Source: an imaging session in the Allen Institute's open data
# VIP cells in a lateral visual area fire between images and fall quiet to a repeated film

A mouse is running when a 30-second film starts, and it speeds up. The VIP interneurons in its lateral visual cortex have their most active half-minute in 75 minutes of recording. The film loops, and the mouse keeps running just as fast. By the third showing the same cells are as quiet as they are when the animal stands still.

VIP cells are often described as carriers of a broad arousal signal. In this mouse running did raise their activity, but what had just been on the screen could override it. Most of the cells fired hardest in the blank gaps between flashed images, and how strongly each one fired depended on which image was being repeated. Even on an empty screen they did not act as a single unit: cells at one end of a 400 µm field fluctuated largely apart from those at the other.

## The circuit and the experiment

VIP cells, named for the vasoactive intestinal peptide they contain, are inhibitory neurons whose main targets are other inhibitory neurons, especially somatostatin cells. Somatostatin cells inhibit the dendrites of excitatory neurons, so VIP firing tends to release those neurons from inhibition. Somatostatin cells also inhibit VIP cells in return. In primary visual cortex, VIP cells are recruited by locomotion and weak stimuli and are suppressed by high contrast (Millman et al., 2020, eLife). That much is known from other work. Only VIP cells were observed here, so every mechanism offered below is an inference.

The cells lay in layer 2/3 of the lateral visual area (VISl, or LM) of a six-month-old male mouse. Seventeen were 140 µm deep and ten were 215 µm deep. Nine further outlines were faint ghosts of cells in the other plane and are left out. The calcium indicator GCaMP6f was imaged nine times a second. Activity is given as ΔF/F, the percentage by which a cell's fluorescence exceeds its quiet level, and differences are given in percentage points.

For an hour, natural images flashed for 0.25 s with 0.5 s of grey between them. One image repeated until it was replaced by another from a set of eight, and licking at the change earned water. Occasionally a flash was omitted. Five minutes of grey screen came before and after the task, and ten showings of the film came last. The images were not the ones used in training, but the mouse had met them in three earlier sessions.

The mouse supplied an experiment of its own. For 33 minutes it worked, impulsively, catching 67 of 88 changes but also licking at 7 of 14 sham changes. Then it quit, caught 1 of the remaining 149, and ran for most of the rest of the session.

## The cells surge when a film starts, then fall quiet as it repeats

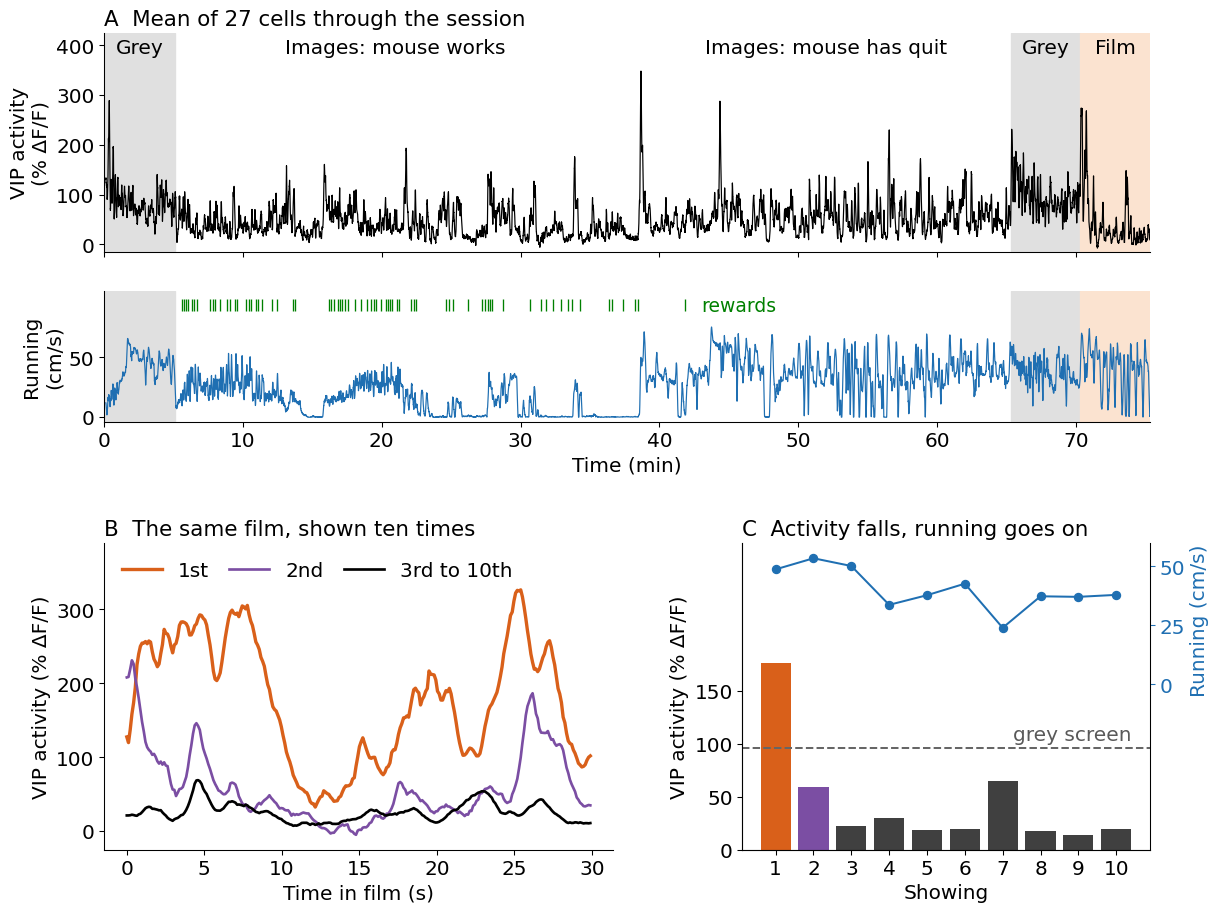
The population averaged 96% ΔF/F on the grey screen before the film. It rose to 177% during the first showing, then fell to 59% in the second and 22% in the third (panels B and C). Of the 27 cells, 26 were most active on the first showing. Over showings three to ten the population averaged 26%, and 26 cells were below their grey-screen level. The surge had given way to suppression in about a minute.

The surge may owe as much to the abrupt change of display as to the film itself. As the film began, the mouse sprinted from 30 to 65 cm/s and its pupil widened by about a quarter, through arousal or a darker screen. The cells had also averaged about 150% in the first half-minute after the flashed images gave way to plain grey.

Running cannot explain the fall. Speed was 49, 54 and 50 cm/s over the first three showings, and pupil diameter differed by less than 2% among them. Mean speed over the last eight showings was 38 cm/s, the same as on the grey screen, when the cells were nearly four times as active. The tissue shifted sideways by less than a micrometre. Raw fluorescence fell by 58% in the cell bodies but only 9% in the neuropil, the mesh of fibres around them.

The cells were still receiving the film. In the later showings, 21 of them kept a weak but repeatable time course (median correlation between showings 0.18 across all cells). Some of that may reflect movement, since the mouse sped up and slowed down at consistent points in the film. The cells could also still fire strongly. In the seventh showing a surge began while the mouse was standing still, and it lifted that showing's mean to 65%.

One plausible mechanism is a shift in the contest between VIP and somatostatin cells. In primary visual cortex, somatostatin cells become more active as a stimulus grows familiar over days, and the signs of familiarity emerge only after viewing has begun (Hayden et al., 2021, Journal of Neuroscience). Growing inhibition would explain why activity ended below the grey-screen level, though adaptation of excitatory input could contribute. This film routinely closes these sessions, so the mouse had probably seen it before. The transition happened only once here, and it cannot distinguish recognition of a repeat from slow adaptation to any moving scene, or from a fading startle that uncovers steady suppression.

## Most cells fire in the gaps, in a consistent order

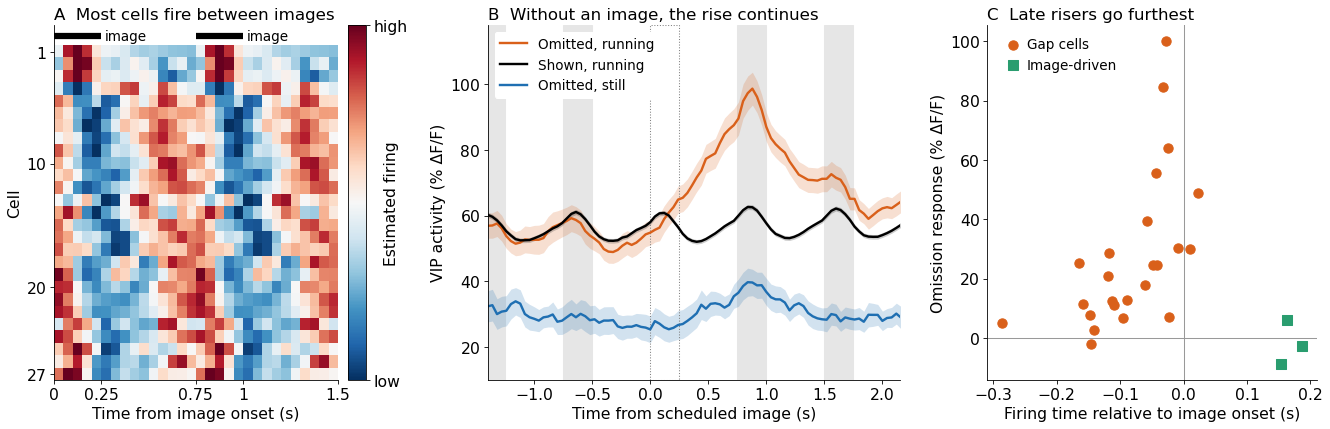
All 27 cells followed the rhythm of the flashes, but only three were driven mainly by the image (panel A, top rows; one average cycle is drawn twice). Their firing, estimated by allowing for the slow decay of calcium, was centred 0.15 to 0.19 s after image onset. All three lay in the upper plane.

The other 24, called gap cells here, built up their firing during the grey interval and were cut back by the next image. Estimated population firing roughly halved within 0.3 s of image onset. One gap cell's firing was centred 0.29 s before onset, and the rest were spread from 0.16 s before it to 0.02 s after. The four latest peaked just after the image appeared and may also respond briefly to it. Absolute times are uncertain by about a tenth of a second, but the order was stable. It repeated between separate halves of the trials with a rank correlation of 0.94. It largely held before and after the mouse quit (0.84) and between different sets of four images (0.76), with the typical cell's timing differing by about 30 ms. The two depths did not differ reliably in the timing of their gap cells.

Garrett et al. (2020, eLife) found that novel images drive VIP cells, whereas familiar images suppress them and leave a ramp between flashes. After only three earlier sessions with these images, this population already behaved in the familiar way. It still responded modestly when one image replaced another. A change of image added significant activity in nine cells, averaging 25 points in the three image-driven cells and 5 points in the rest. It persisted after the mouse quit, so it did not depend on licking or water.

The simplest reading is that each image recruits inhibition onto most VIP cells, and that they escape from it at different rates.

## An omitted image lets the cells keep climbing

Across 161 omissions, 20 cells became significantly more active. The population gained 25 points on average, peaking just after the next image arrived (panel B above). Such responses are often read as surprise. Three observations suggest that much of this one is release from suppression.

First, the rise in estimated firing did not steepen when the image failed to appear. The ramp already under way simply continued. Second, it reached about the level that the cells held on a blank screen. During running in the last ten minutes of the task, the population peaked at 62% after an ordinary gap and at 101 ± 10% after an omission (mean and standard error). During running on the grey screen that followed, it averaged 98%. The closeness may be coincidence, since activity was still rising when the next image arrived. Third, the cells that gained most from an omission tended to be those that gained most from minutes of grey screen, when no image was due (rank correlation 0.59).

A cell's place in the ordinary cycle also predicted its omission response (panel C). The twelve earliest gap cells gained 12 points and the twelve latest gained 44. Across gap cells the rank correlation was 0.64, or 0.45 after allowing for each cell's overall signal size. Early cells seem to finish recovering within a normal gap, while late cells are still climbing when the next image interrupts them. Electrical recordings in the same task likewise found that visual cortical firing ramps through an omission without a break (Nitzan and Buzsáki, 2025, Science Advances).

One event argues against pure release. When the flashes ended for good, the population overshot to about 235% some four seconds later before settling. The grey-screen level is therefore no ceiling, and rebound or surprise may add to the response when the blank lasts longer.

## Firing in the gap depends on which image is being repeated

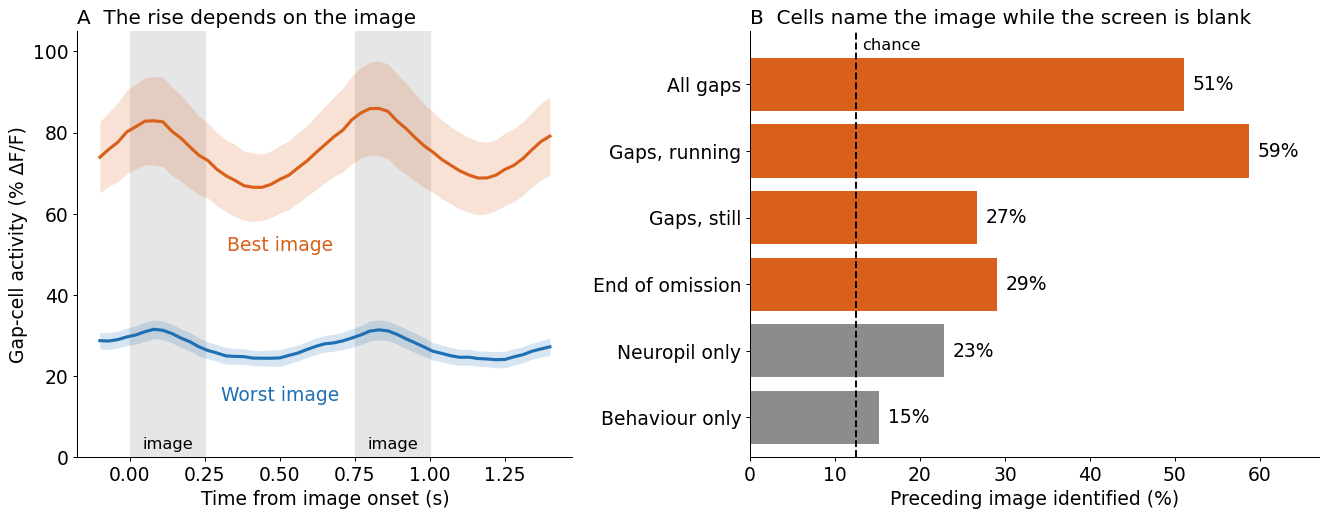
The grey screen was identical after every image, but the cells' activity on it was not. In 24 of the 27 cells, activity late in the gap depended significantly on the image being repeated. The typical cell was 2.7 times as active with its best image as with its worst, measured on trials other than those used to choose them. Single cells were noisy, and image identity explained a median 7% of their variation from gap to gap.

This was more than calcium left over from a response to the image. Leftover calcium would fall fastest after the best image. Instead, gap cells rose by 14 points during the gap after their best image and by 4 points after their worst (panel A). The difference ran in that direction in 21 of the 24 gap cells.

Together, the cells' calcium levels in one gap identified the image in 51% of held-out cases, where chance is 12.5% and shuffled labels never exceeded 18% (panel B). Those levels accumulate over repeated flashes and were just as informative during the flash itself (49%). Firing estimated within the gap alone gave 20 to 30%.

The calcium levels of the gap cells by themselves reached 45%. The code was stable enough that patterns from the working period identified 49% of images after the mouse quit. Running, pupil, eye position and brain motion together gave only 15%, and removing their influence left the cells' accuracy intact. The neuropil, which includes VIP fibres, gave 23%.

The cells shared some preferences: one image was best for 12 of them, and another was worst for 13. Yet the population's average level gave only 20% accuracy, so most of the information lay in which cells were active. That pattern changed slowly. In the first gap after a change it still pointed to the old image more often than the new one (36% against 19%), and it reached full accuracy at about the fourth gap. Slow calcium decay accounts for at least part of this lag.

Earlier work on this task reported that VIP omission responses carry no information about image identity (Najafi et al., 2025, iScience). The present cells do not clearly contradict that. They identified the image at the end of an omission in 29% of cases, but only in 14 to 20% once lingering calcium was discounted. No single cell's extra rise during omissions depended significantly on the image. The firm result concerns ordinary gaps.

Each image may leave a different after-effect in the surrounding network, through rebound excitation or lingering inhibition, with each VIP cell sampling a different part of it. This need not be a memory that the mouse uses. It was just as clear when the animal ignored the task.

## Running amplifies the pattern, while task engagement and reward add little

During the image hour the population averaged 58% when the mouse ran and 25% when it stood still. Running significantly raised activity in 18 cells. It also strengthened the visual signals. The omission response was 32 points during running and about 10 at rest. Image identification was 59% during running and 27% at rest, or about 31% when resting patterns were learned separately. Pupil size rose with running, so movement and arousal cannot be cleanly separated.

Quitting the task made no detectable difference, although it happened once and cannot be separated from the passage of time. Comparing only periods of running, the omission response was 29 points before the mouse quit and 34 afterwards, a difference uncertain by about 8 points. Image identification was 58% before and 59% afterwards.

The cells responded especially strongly to the end of a long rest. In five runs that began after more than 20 s of stillness, they averaged 140% over the first few seconds. They had fallen to 79% by 15 to 20 s, although average speed had not dropped. In 132 runs that followed brief pauses they reached only 52% at a similar speed. The largest peak of the session came as the mouse ended a three-minute rest and abandoned the task. These few events suggest a burst of neuromodulatory input, perhaps acetylcholine or noradrenaline, at the transition into arousal.

Water produced no such burst. Across 72 rewards, activity fell from 56% to 33%. Twenty cells declined significantly and none rose. Much of this probably reflects stopping to lick: unrewarded licks during running also lowered activity, and the 15 rewards that came at rest changed little (28% to 31%). By contrast, reward activated 83% of responsive VIP cells across dorsal cortex in mice learning an auditory task (Szadai et al., 2022, eLife). Long training may have made the water too predictable here, or the continuing images may have masked the response.

## Neighbouring cells share fluctuations with or without images

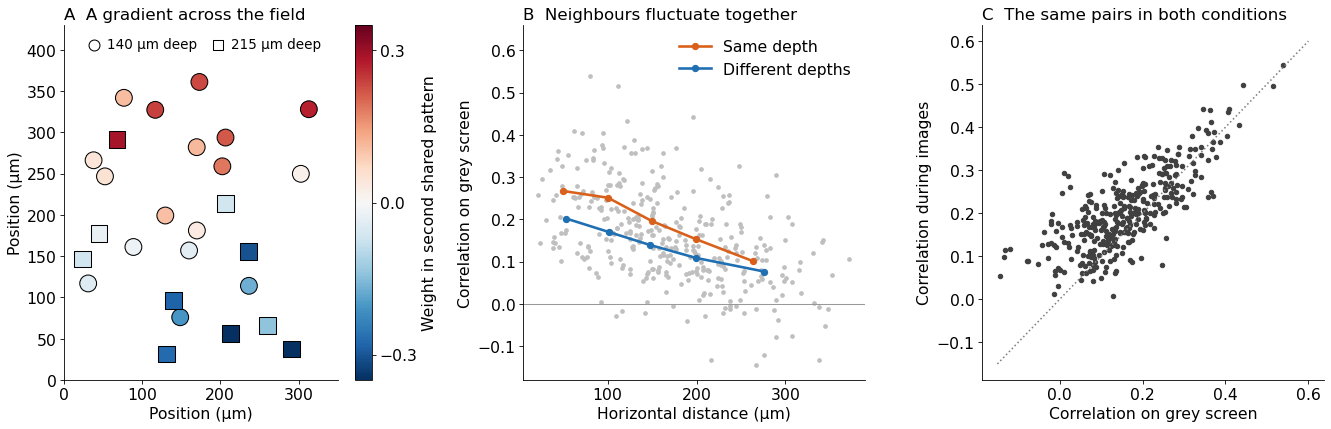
On the grey screen the cells fluctuated together even after running, pupil, eye position and brain motion were accounted for. The strongest shared pattern raised and lowered all 27 cells at once and held 20% of the variance. A second held 11%, where shuffled data gave at most 7%. It distinguished one end of the field from the other, and a cell's part in it followed its position closely (correlation 0.90, panel A). This pattern faded over a second or two and ran in the same direction at both depths.

Pairs less than 100 µm apart had a mean correlation of 0.23, against 0.09 for pairs more than 200 µm apart (panel B). The decline was about three times as steep along the gradient as across it. Pairs in different planes showed the same decline, from 0.19 to 0.08, suggesting that the shared activity extends vertically through at least 75 µm of cortex.

These partnerships lasted. They were similar in the two grey periods an hour apart (rank correlation across pairs 0.56). They also closely matched the fluctuations around the average image responses during the task (0.73, panel C). They had much less to do with shared image preferences (0.22), and neighbours were no more alike in preference than distant cells.

The gradient lay along the microscope's slow scanning direction, which calls for caution. However, it held among the brightest cells, with or without subtraction of neuropil, and between moments more than half a second apart. That makes scanning noise an unlikely source. One plausible biological source is common input from local excitatory neurons, perhaps organised by the map of visual space, which was not measured here. Direct coupling among VIP cells could contribute.

## What this suggests about the circuit

In this one mouse, VIP activity reflected three things. Running and arousal raised its overall level. Recent visual input shaped when the cells fired and which ones did, and could cancel the effect of running altogether. Local fluctuations tied each cell to its neighbours, weakening over one or two hundred micrometres, mainly along one axis.

If these cells disinhibit excitatory neurons as VIP cells do elsewhere, the lateral visual area is most released when an active animal faces a blank or a scene that has just begun, and least when the same scene keeps playing. That remains a guess about function. Recording somatostatin cells alongside them, and switching to a different film after the third showing, would test both the proposed source of the suppression and whether it is specific to what has been seen.

